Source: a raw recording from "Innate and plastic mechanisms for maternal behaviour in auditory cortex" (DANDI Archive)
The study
Pups away from the nest emit ultrasonic distress calls, and virgin females can learn to retrieve them while co-housed with a mother and litter. The authors imaged calcium in excitatory or inhibitory neurons of auditory cortex in female mice during pure tones, recorded pup calls and calls morphed faster or slower.

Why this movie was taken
It is one of many recordings made to compare sound responses between animals with different pup experience; it was not chosen for what it shows. This is the left auditory cortex, in vivo, of a pup-experienced (co-housed) virgin female, C57BL/6. Two-photon imaging of a calcium indicator (not named) in excitatory neurons; a cell brightens as calcium rises with firing. Pup calls with changed intervals between syllables were played, but sound times are not stored. The metadata list 61f among the prototypical calls; the other label numbers are unexplained. One grey panel, 232 frames about 0.26 s apart, 0 to 59.14 s, cut from raw frames 541-774 of 840. Running mean of 3 frames (0.8 s), light smoothing, fixed contrast, gamma 0.85, enlarged 1.5-fold. Motion and bleaching are uncorrected, so shifts of tissue or focus can also change brightness. No scale; orientation may be rotated or mirrored.

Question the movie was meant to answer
Which excitatory neurons, if any, change their calcium signal while tempo-morphed pup calls are played, and when?

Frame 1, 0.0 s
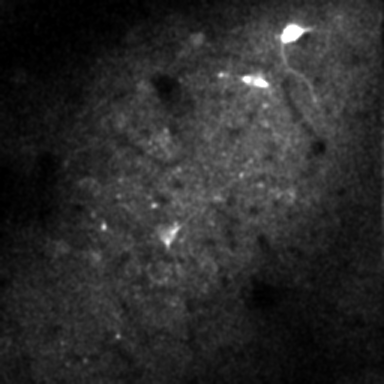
Excitatory neurons of the left auditory cortex sit here in a felt of dendrites and axons. They receive sound-driven input from thalamus and from neighbouring cortex; when they spike, voltage-gated channels admit calcium and the indicator brightens, then fades as calcium is pumped out, a slow trace of spiking. The experiment asks whether altering the gaps between pup-call syllables changes which cells fire in a female who has lived with pups. In other co-housed virgins, left auditory cortex responses to played pup calls grow up to the day retrieval begins [PMC8387235].

At this moment most cells appear to be at low calcium: their somata are faint rings or patches barely above the neuropil, as expected where indicator fills cytoplasm around a dark nucleus. A few stand out. One saturated soma sends a thin, curving neurite past a straight dark, probably vascular channel; an elongated, two-lobed bright structure beside it could be a soma or thick processes. Far from both, a triangular, pyramidal-looking soma extends a process, probably a dendrite. Small puncta are probably dendrites or boutons cut in cross-section. One frame cannot separate firing from high indicator expression or damage-related calcium loading, and saturation could hide further rises in the brightest cell. Dark gaps are probably blood vessels, which carry no indicator.

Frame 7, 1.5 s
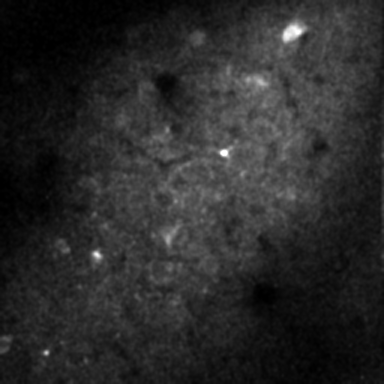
Several excitatory neurons are probably clearing calcium from earlier firing. The saturated soma keeps its place and outline while it begins to dim, and its thin curving neurite is lost first, by about 1 to 1.5 s; the two-lobed structure beside it falls to less than half its starting signal, and the triangular soma, after a slight rise, falls by about half. Thin processes fading ahead of somata is the expected order, since dendritic calcium signals rise and decay faster than somatic ones in other cortical pyramidal cells [PMC6974354].

Other structures gain calcium meanwhile. A compact bright body with fine processes appears from about 0.8 s and saturates by 1.0 to 1.3 s, probably a thick dendrite or soma edge, and a small body at the lower left brightens steadily.

The cortex also makes a small movement: the straight vessel loses some outline as the curved one stays sharp, and the fine texture of the neuropil changes from about 1 s. A modest focus shift therefore probably adds to some of these changes, though it need not be their main cause. No call response can be assigned to this interval.

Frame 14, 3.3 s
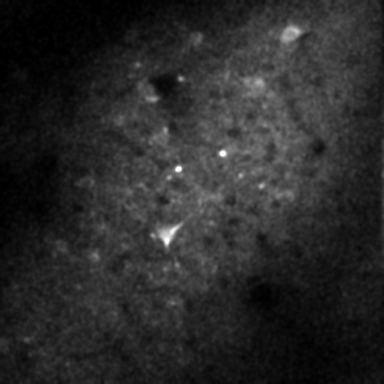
The triangular neuron probably begins to fire. Its soma stays dim until about 2.8 s, then brightens to saturation by 3.3 s in the same place, as its tapering, probably dendritic process reappears. Separate puncta above it light up in the same half second, perhaps from shared input or as parts of other active dendrites.

The small focus shift of the previous interval reverses here: the neuropil texture changes most near 1.8 s and recovers by about 3 s, and the curved dark vessel keeps much the same contrast throughout. This return separates calcium from focus. The soma that was saturated at the start keeps dimming to a ring, with no rebound as the plane comes back, so calcium clearance is the better explanation. The compact bright body stays saturated across both positions and loses its fine processes while it rounds up, as expected of a real calcium rise in a thick process. The lower-left body peaks at 1.8 s and fades, so focus may have helped its peak.

The triangular cell is a candidate for activity, but not a demonstrated call response.

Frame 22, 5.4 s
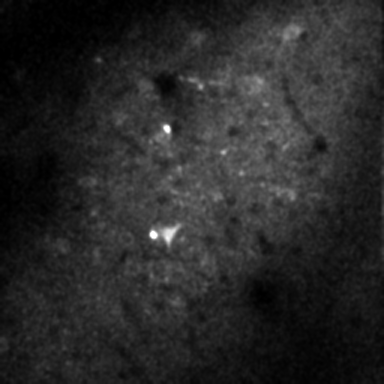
The triangular neuron probably fires a burst that loads both soma and dendrites with calcium. At 3.6 s thin processes run from its soma in at least three directions, one a long line; by 5.1 s they are nearly gone, while the soma, saturated to about 5 s, only then dims. Soma and arbor brighten together, the arbor clears first, and the dark vessels keep their contrast, which favours calcium entry over a change of slice.

Other structures, probably neurites cut across, join within the same second. A round body beside the triangular soma, where its left-hand process approaches, and another below the large dark gap go from faint to saturated by about 4.1 s and persist, while the central puncta fade over the next second. A beaded process, possibly an axon or dendrite, appears beside that gap at 4.4 s. The round bodies rise fast and stay fixed, so local or back-propagated calcium is likely; they could belong to cells sharing the triangular neuron's input.

The soma saturated at the start continues to clear calcium and is a faint ring by 5.1 s. No call response can be assigned.

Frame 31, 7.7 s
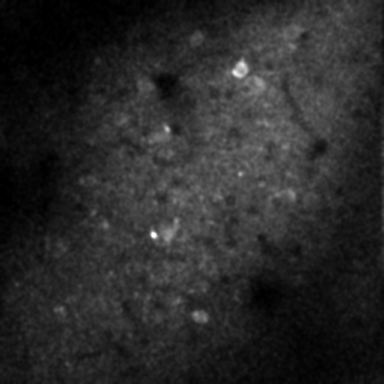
Several excitatory neurons begin to fire almost together. A soma below the centre, a smaller body at the lower left and a ring-shaped soma near the top all leave background at 5.9 to 6.1 s and are plainly bright by 6.7 s. The vessels stay in place, the tissue does not jump at this moment, and the cells lie far apart, so calcium entry from firing is much likelier than refocusing. Onsets this tight across the field suggest shared input, from a sound or from ongoing cortical activity.

Their later courses differ. The ring soma dips slightly, then climbs to its brightest at 7.7 s, its dark centre being the nucleus; its touching neighbour rises only modestly, peaks near 6.7 s and is fading by 7.7 s, as is the lower-left body, while the soma below the centre holds a plateau.

Elsewhere calcium is probably being cleared: the beaded process is gone by 6.7 s, the triangular soma fades, and the round body by the gap dims. The ring, lower and lower-left cells are the best candidates so far for a shared response, but one event without sound times cannot tie them to a call.

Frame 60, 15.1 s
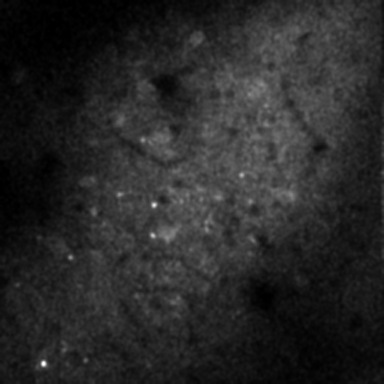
Several excitatory neurons probably finish calcium transients here as indicator calcium is cleared after firing. The ring soma dims by 9.0 s and is only a faint ring by 10.2 s, its nucleus still outlined, so its fall is better explained by clearance than by the cell leaving the plane. The soma below the centre first rises to a second peak near 8.7 s and the lower-left body rebrightens at about 9.0 s; both then fall together and are nearly gone by 10.2 to 11 s. A second peak shared by two distant cells suggests a second volley of common input.

The triangular neuron brightens with its process from 9.0 s, reaches saturation briefly and fades by about 10.2 s, with a lower shoulder to 12 s; its fixed position favours another burst of spikes. The round body beside it dims only slowly, over several seconds.

Puncta appear at 13.3 to 15.1 s, one of them saturated at the lower left. The vessels and resting somata keep their places, so these are probably neurites with local or back-propagated calcium, though a small focus change cannot be excluded. No change can be tied to a call.

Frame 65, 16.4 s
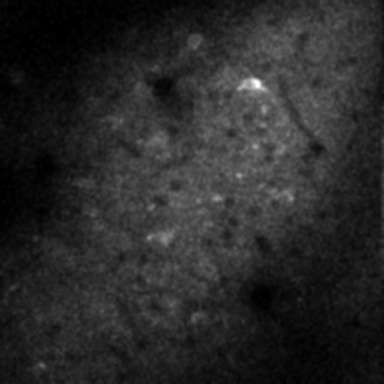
A neuron beside the straight dark channel, probably a vessel, brightens abruptly, from a faint patch at 15.4 s to saturation by 15.9 s, then holds to 16.4 s. It appears as a flat-based cap with thin processes at its edges, in the place of the two-lobed structure of the first frame rather than of the soma saturated then. A calcium rise from a burst of spikes fits this fast onset and slow hold, and the onset comes before the tissue makes a small sideways jump at about 16.1 s.

That jump could contribute to what follows: the saturated lower-left punctum and the central puncta fade, nearly gone by 16.4 s. Calcium clearance could do the same, and the two cannot be separated here. The triangular soma persists while the punctum beside it dims.

The soma below the centre begins to brighten again from 15.9 s, about ten seconds after its previous onset, with the lower-left body following faintly by 16.4 s. The cap neuron is the clearest new candidate for activity, but saturation hides its true peak and nothing links it to a call.

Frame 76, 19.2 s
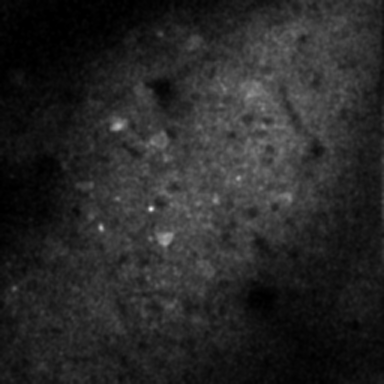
The soma below the centre fires a second time together with the lower-left body. It rises from 15.9 s, peaks near 17.7 s and is nearly gone by 19.5 s, while the lower-left body shows a weaker, briefer rise. The same pair brightened together about ten seconds earlier, so a repeating shared input, possibly the sound, becomes plausible.

The cap neuron probably clears its calcium: its bright cap fades from 16.9 s to a broader, dim patch by 17.9 s, when fine processes just beneath it light up. The triangular soma and an oval body beside the curved vessel brighten by 17.9 s; the oval climbs to 18.9 s and stays bright while the triangle fades slightly. One punctum beside the cap neuron saturates at 17.9 s and has almost gone by 18.7 s, when another near the centre emerges; these are probably active neurites cut across.

The cortex also slides sideways over these seconds by a fraction of a soma's width and does not return. The neuropil texture is nearly the same before and after, so most cells stay in the plane, but a slightly different slice could add to the cap neuron's change of outline.

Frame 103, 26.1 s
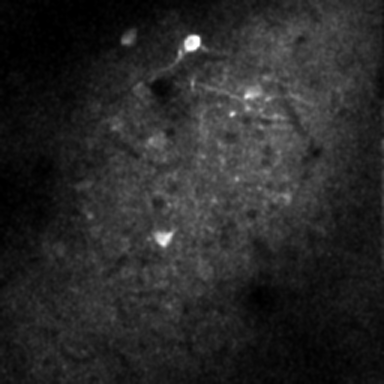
Four excitatory neurons probably fire in turn here. Each soma is already faintly visible before it brightens, the dark vessels stay in place, and the staggered onsets argue against one common depth shift.

The triangular neuron rises from 20.0 s and saturates by 20.5 s as thin dendrites light up around it. They fade by 21.5 s while the soma stays saturated to about 23.8 s, as expected if thin processes, with more membrane per volume, clear calcium faster. It dims by 25.1 s and partly recovers at 26.1 s. Almost with its first rise, a soma at the upper left edge of the group brightens from 20.2 to 21.2 s and then fades slowly. The cap neuron saturates by 23.6 to 23.8 s, now chiefly along its base with a side process, then declines; whether this is another part of the cell lit at 15.9 s or an overlapping neighbour is unclear.

The top soma, a rounded cell beyond the dark gap, jumps from a dim ring to saturation between 25.1 and 26.1 s, with a neurite running back toward the gap. It is a different cell from the one saturated at the start, which lies past the straight channel and stays dim. Long processes near the cap neuron brighten with the top soma, but their parent cell is unclear. Nothing ties these transients to calls.

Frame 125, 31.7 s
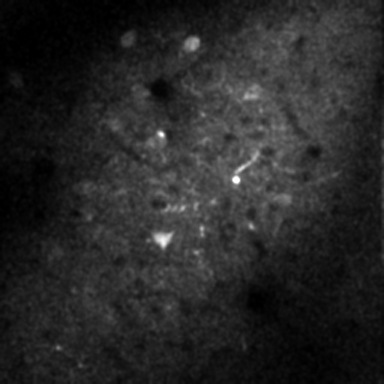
Separate neurons and their dendrites probably fire in turn, now including cells whose somata are not in this plane. The top soma stays saturated until about 27.1 s, then loses its neurite by 28.9 s and dims, as expected when calcium is cleared. The triangular neuron fades to 28.9 s, rises from 29.2 s, saturates by 30.0 s with thin dendrites, and is falling by 31.7 s; this repeated rise from one spot suggests another burst of spikes.

The lower rounded soma and the small lower-left body brighten together a third time, from about 26.4 s, and are gone by about 30.5 s. Their onsets now fall near 5.9, 15.9 and 26.4 s. So regular a beat in two distant cells is what a stimulus repeated about every ten seconds would produce, although an internal rhythm is not excluded.

A small central punctum, dim but fixed in place, saturates by about 31.2 s together with a curving branch. It is probably an apical dendrite cut across, carrying calcium from a deeper cell's spikes or from local dendritic events. A beaded neurite and other puncta light up at about the same time, perhaps from shared input. The vessels and resting somata keep their outlines.

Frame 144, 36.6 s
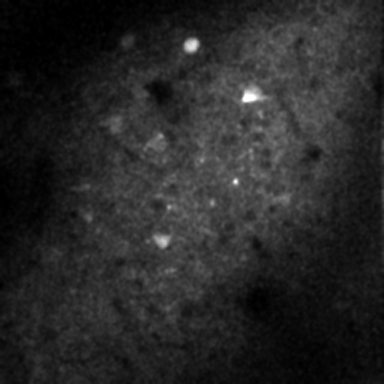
Excitatory neurons probably fire again in separate bursts. The top soma jumps from a dim, still-elevated disc to saturation between 33.3 and 34.3 s, lighting its neurite; the neurite then fades before the soma, which is dimming by 36.6 s. The triangular neuron, dimming to about 33.5 s, rises again at the same time, perhaps through shared input. The cap neuron stays dim until 35.1 s, then brightens from 35.3 s to saturation by about 36 s along its base and a side process. Its dim, broader patch is visible before it brightens, with vessels steady, so this is calcium entry into a resident cell.

Dendrites of out-of-plane cells probably contribute too. The curving branch is gone by 33.3 s, while its punctum dims slowly through 36.6 s, as expected if a thicker trunk clears calcium more slowly. Two puncta below the triangular soma peak near 33.5 s and fade.

The lower rounded soma stays at background for almost the whole interval, so these bursts do not share its ten-second beat. No call link can be made for them.

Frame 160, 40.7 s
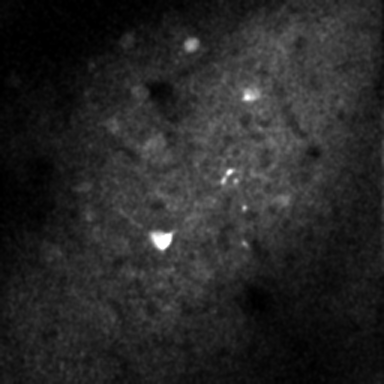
The lower rounded soma and the small lower-left body fire together for a fourth time. Both leave background at about 36.4 to 36.6 s, ten seconds after their previous onset; the soma peaks near 37.9 s and is gone by 39.7 s, the body is shorter. Thin neurites beyond the straight channel brighten weakly with them. This regularity strengthens the case for a repeated stimulus, with sound the likeliest one.

Other cells clear calcium from earlier bursts, then several fire almost together off this beat. The cap neuron's bright base fades by 38.7 s, the triangular neuron dims to about 38.4 s, and the top soma declines more slowly and is still visible at 40.7 s. Between 39.9 and 40.7 s the triangular neuron saturates and a thin dendrite appears to its left, while the central curving branch and two puncta below it light up and the cap's base brightens modestly. Shared input could synchronise them. The curved vessel blurs at 38.7 s, so brief depth movement probably contributes to smaller changes.

The branch now outshines its neighbouring punctum, unlike at 31.2 to 31.7 s, which weakens the idea that they form one uniformly active dendrite; local dendritic calcium or separate parent cells are possible.

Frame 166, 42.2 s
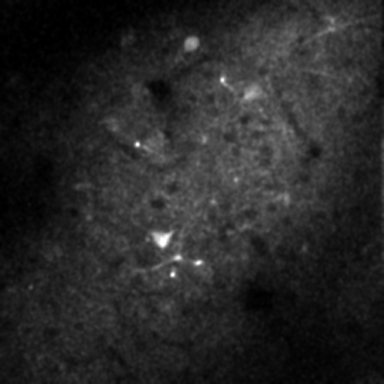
Calcium is probably being cleared from the last burst while dendrites of other, mostly out-of-plane neurons light up. The triangular soma falls slowly from saturation and its thin left-hand dendrite is lost by 42.2 s, while the cap's bright base dims and the top soma barely changes. The central branch is nearly gone by 41.7 s but its neighbouring punctum persists, supporting separate parent cells or dendritic compartments.

A punctum on the curved vessel's inner side, next to a rounded resting soma, appears at 41.0 s and brightens with a short process by 41.5 s. About a second later, a branching neurite and puncta below the triangular soma, a process near the cap neuron and long, distant neurites brighten together. The triangular and cap somata are dimming, so these neurites are probably not carrying their spikes; input shared by other cells could explain the timing. The dark vessels stay in place, but the curved one sharpens, so a small focus shift may contribute. No call link can be made.

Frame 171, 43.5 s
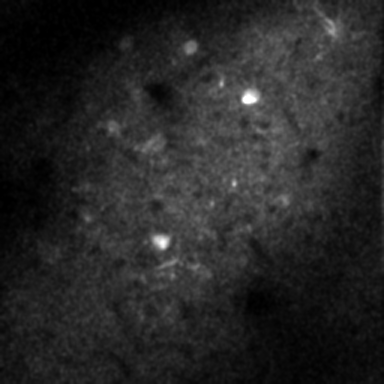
The cortex most likely shifts through the imaging plane between 42.8 and 43.3 s, so a slightly different slice of the same neurons is now in view. The somata and dark channels are displaced together, the curved vessel loses contrast, and the triangular soma rounds off while staying bright. Over the same half second the branching neurite and puncta below it shrink to a faint streak, the punctum beside the curved vessel fades, the one near the cap neuron dims to a short rod, and the distant neurites show a differently oriented branch.

The cap neuron, dim until 42.8 s, brightens by 43.0 s and saturates by 43.3 s. A spike-driven calcium rise is possible, but its outline also becomes more compact and rounded, so the plane may simply cut a brighter part of the cell; both could contribute. The triangular and top somata do not brighten with it.

Because the neurites appeared as the curved vessel sharpened and vanish as it blurs, the earlier suggestion of shared input is weakened. No call response can be assigned.

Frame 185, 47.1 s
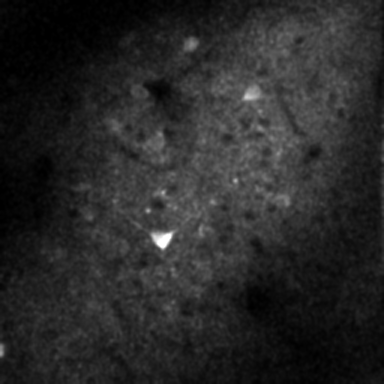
The triangular neuron probably fires again here, after the cortex has slid back toward its earlier plane. From 43.5 to 44.8 s the curved vessel sharpens, the streak below the triangular soma and the distant neurites vanish, and the cap neuron drops from saturation to its usual broader, dimmer outline. Its base brightens again at 45.8 to 46.3 s as the vessel blurs, so its saturation at 43.3 s was probably largely a change of slice.

The triangular soma dims slowly until 45.8 s, brightens by 46.6 s and saturates at 47.1 s, when thin dendrites appear from its two upper corners. The vessels and other somata look much the same at 44.8 and 47.1 s, which favours calcium entry over refocusing. Two puncta above it light up with it; they could be its own dendrites or those of cells sharing its input. Two other puncta, seen at 44.8 to 45.3 s, disappear during the blur and are less secure. The lower rounded soma is only just leaving background at 47.1 s, on its ten-second beat; the triangular cell rose before it.

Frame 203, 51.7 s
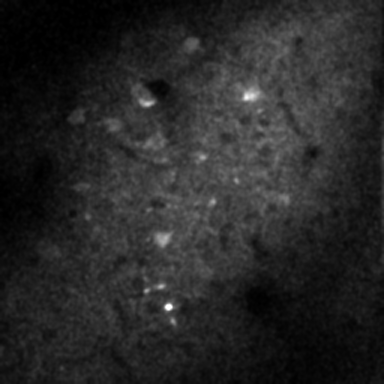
The lower rounded soma and the small lower-left body fire together for a fifth time, again about ten seconds after the last. The soma leaves background at 46.9 s, peaks near 48.6 s and is nearly gone by 50.7 s, and neurites beyond the straight channel brighten with it. Five such returns make a repeated stimulus the best explanation, although the sound log is needed to prove it.

Other neurons fire in sequence as the triangular cell clears its calcium. Its thin dendrites and the two puncta above are largely lost by 47.9 s, while its soma fades more slowly. A ring-shaped soma at the left of the group emerges from background by 50.2 s and fades through 51.7 s; a brief focus shift coincides with its onset, but the slow fade outlasts it, so a transient is likelier.

The faint soma against the dark, probably vascular gap near the top develops a bright crescent by 50.9 s, strongest near 51.5 s, in the same spot that flashed at 3.3 s; this could be its cytoplasm or the edge of another cell. A lower punctum saturates by 50.9 s, and flanking neurite fragments join it as the cap neuron's base brightens at 51.7 s, perhaps through shared input.

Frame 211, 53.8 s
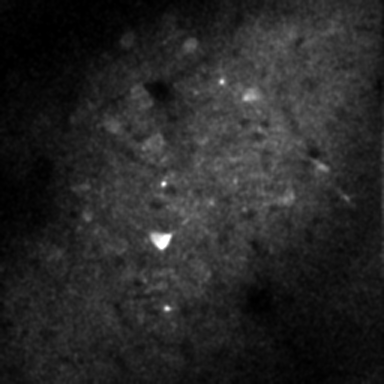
The triangular neuron probably fires again, just after neurites of other cells light up. Its soma starts to brighten at about 52.7 s and is saturated by 53.5 to 53.8 s, with a thin dendrite running from its upper right corner; its fixed position favours calcium entry.

A punctum above it and another beside the cap neuron emerge together at 52.7 s and are bright by 53.0 s. A long, thin neurite then runs from the first and is nearly gone by 53.8 s while the punctum persists, as expected if a thicker trunk clears calcium more slowly. A faint process links the second punctum toward the cap neuron, but that soma has dimmed, so its spikes probably do not explain the signal. Near the far dark channel, separate neurite segments brighten by 53.5 s. Shared input could explain this sequence.

The crescent beside the upper gap and the lower neurite fragments fade meanwhile. The curved vessel blurs, so focus may contribute, and no call link can be made.

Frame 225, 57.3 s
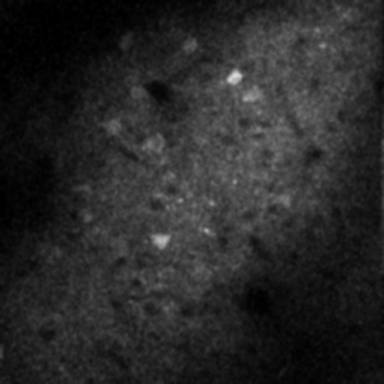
A compact, soma-sized neuron beside the cap neuron fires at the end of this interval, rising from background to near saturation between 56.8 and 57.3 s. It sits where the ring-shaped soma was at 7.7 s, so it is probably that same resident cell firing strongly again. The lower rounded soma and the small lower-left body begin to brighten with it at 56.8 to 57.1 s, as do thin neurites beyond the straight channel. This is the sixth such onset, once more about ten seconds after the last, so the cell probably joins a response to a repeated stimulus. The tissue makes a small shift at the same moment, but similar shifts at other times did not light these cells.

The triangular neuron meanwhile clears calcium, near saturation until about 55.3 s and then fading steadily, its thin dendrite lost by about 55.0 s. The puncta from the previous burst and the distant neurite segments fade first. At 55.0 s a different set appears: a saturated punctum above the triangular soma, short neurites to its right, and processes under the cap. The straight dark channel sharpens then, so refocusing may contribute to their onset; most are gone by 56.8 s.

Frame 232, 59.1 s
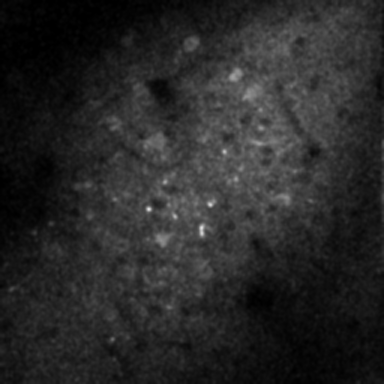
Calcium is probably being cleared from the compact ring neuron beside the cap while neurites of other, mostly out-of-plane cells light up. Its soma peaks at about 57.6 s and is already dimming by 57.9 s, and it keeps fading smoothly as the tissue, displaced since 56.8 s, slides back by about 58.1 s. The fall continues at one spot across both positions, supporting a transient in a resident cell. The lower rounded soma and lower-left body crest weakly at about 58 s and are fading by 59.1 s. The triangular soma keeps fading, so its spikes probably do not drive the new signals.

A punctum above the triangular soma and a thin process below the cap appear by 58.4 s. A short, upright neurite beside the triangular soma, which also flashed near 21.5 and 30.7 s, and several puncta then brighten steadily to 59.1 s, some to saturation. Their onset coincides with the straight channel sharpening as the tissue returns, so refocusing probably contributes. That channel changes little after 58.4 s, however, so the continued rise suggests calcium entry, perhaps from shared input. Movement or arousal could accompany both. Sound drive is likely for the ring, lower and lower-left cells, but the missing sound times leave it unproven.

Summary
Excitatory neurons of auditory cortex admit calcium when they spike, so each burst brightens soma and dendrites before calcium is cleared. Two kinds of activity overlap here. A lower rounded soma and a small lower-left body brighten together six times, with onsets near 5.9, 15.9, 26.4, 36.4, 46.9 and 57 s, about 10.2 s apart. A ring-shaped soma beside the cap neuron joins strongly at the first and last (peaks 7.7 and 57.6 s) and only faintly between; thin neurites beyond the straight vessel follow weakly in most repeats.

The brightest cells ignore this beat. The triangular neuron peaks near 3.6, 9.5, 20.5, 26.4, 30.2, 34.3, 40.7, 47.1 and 54 s, its dendrites fading before its soma. The cap neuron peaks near 16 s, 23.8 s and 36.4 s, and a rounded soma beyond the dark gap near 26.6 and 34.6 s. A separate soma past the straight channel, saturated at 0.0 s, clears over about 8 s (time constant 2.6 s) and stays dim.

The tissue slides sideways between 16 and 20 s and makes brief focus shifts, clearest near 1.8, 43.3, 46.4 and 50.2 s. These confound some neurites and the cap neuron at 43.3 s, but not the repeated responses: those show no comparable rise at other shifts.

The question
The movie answers the question in part. Three cells probably respond to a stimulus repeated about every 10.2 s: the lower rounded soma and lower-left body most reliably, the ring soma less so. Sound is the likeliest cause, because the same three cells keep the same interval in a second morphed-call recording of this field, and none shows it in the recording with tones, although tones may follow another schedule. The triangular, cap and top neurons fire often but without that timing, so their bursts are probably ongoing activity. A sparse, reliable set among many other cells also occurs in auditory cortex trained on sounds [PMC7459331]. The movie cannot prove the link or assign any burst to a tempo, because sound times are missing and no silent period or prototype call is marked. Saturation hides true peaks in the brightest cells.

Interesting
1. The lower rounded soma's response varies several-fold between repeats: large and long at 6 s, with a second peak near 8.7 s shared by the lower-left body, and smallest at 57 s. Different call tempos could do this, and so could ordinary trial-to-trial variability. Confidence is moderate that the response is sound-driven, low that its size reports tempo. Aligning every repeat to the stimulus order would decide.

2. The ring soma fires strongly at 6 and 57 s but barely at the four repeats between, when the lower soma still responds. It may prefer certain call timings, or need a permissive brain state. Confidence is low with two strong events. Many repeats of each tempo, with pupil and movement recorded, would separate these.

3. Fixed puncta flash without a visible soma firing; the central one stays in place from 0 to 59 s and saturates near 31.2 s with a curving branch that at 40.7 s outshines it. They are probably dendrites of out-of-plane cells. Purely local events are possible, but in visual cortex very few tuft events occur without the soma [PMC6974354]. Confidence is moderate for dendrites, low for local events. Volume imaging that traces each to its soma would decide.

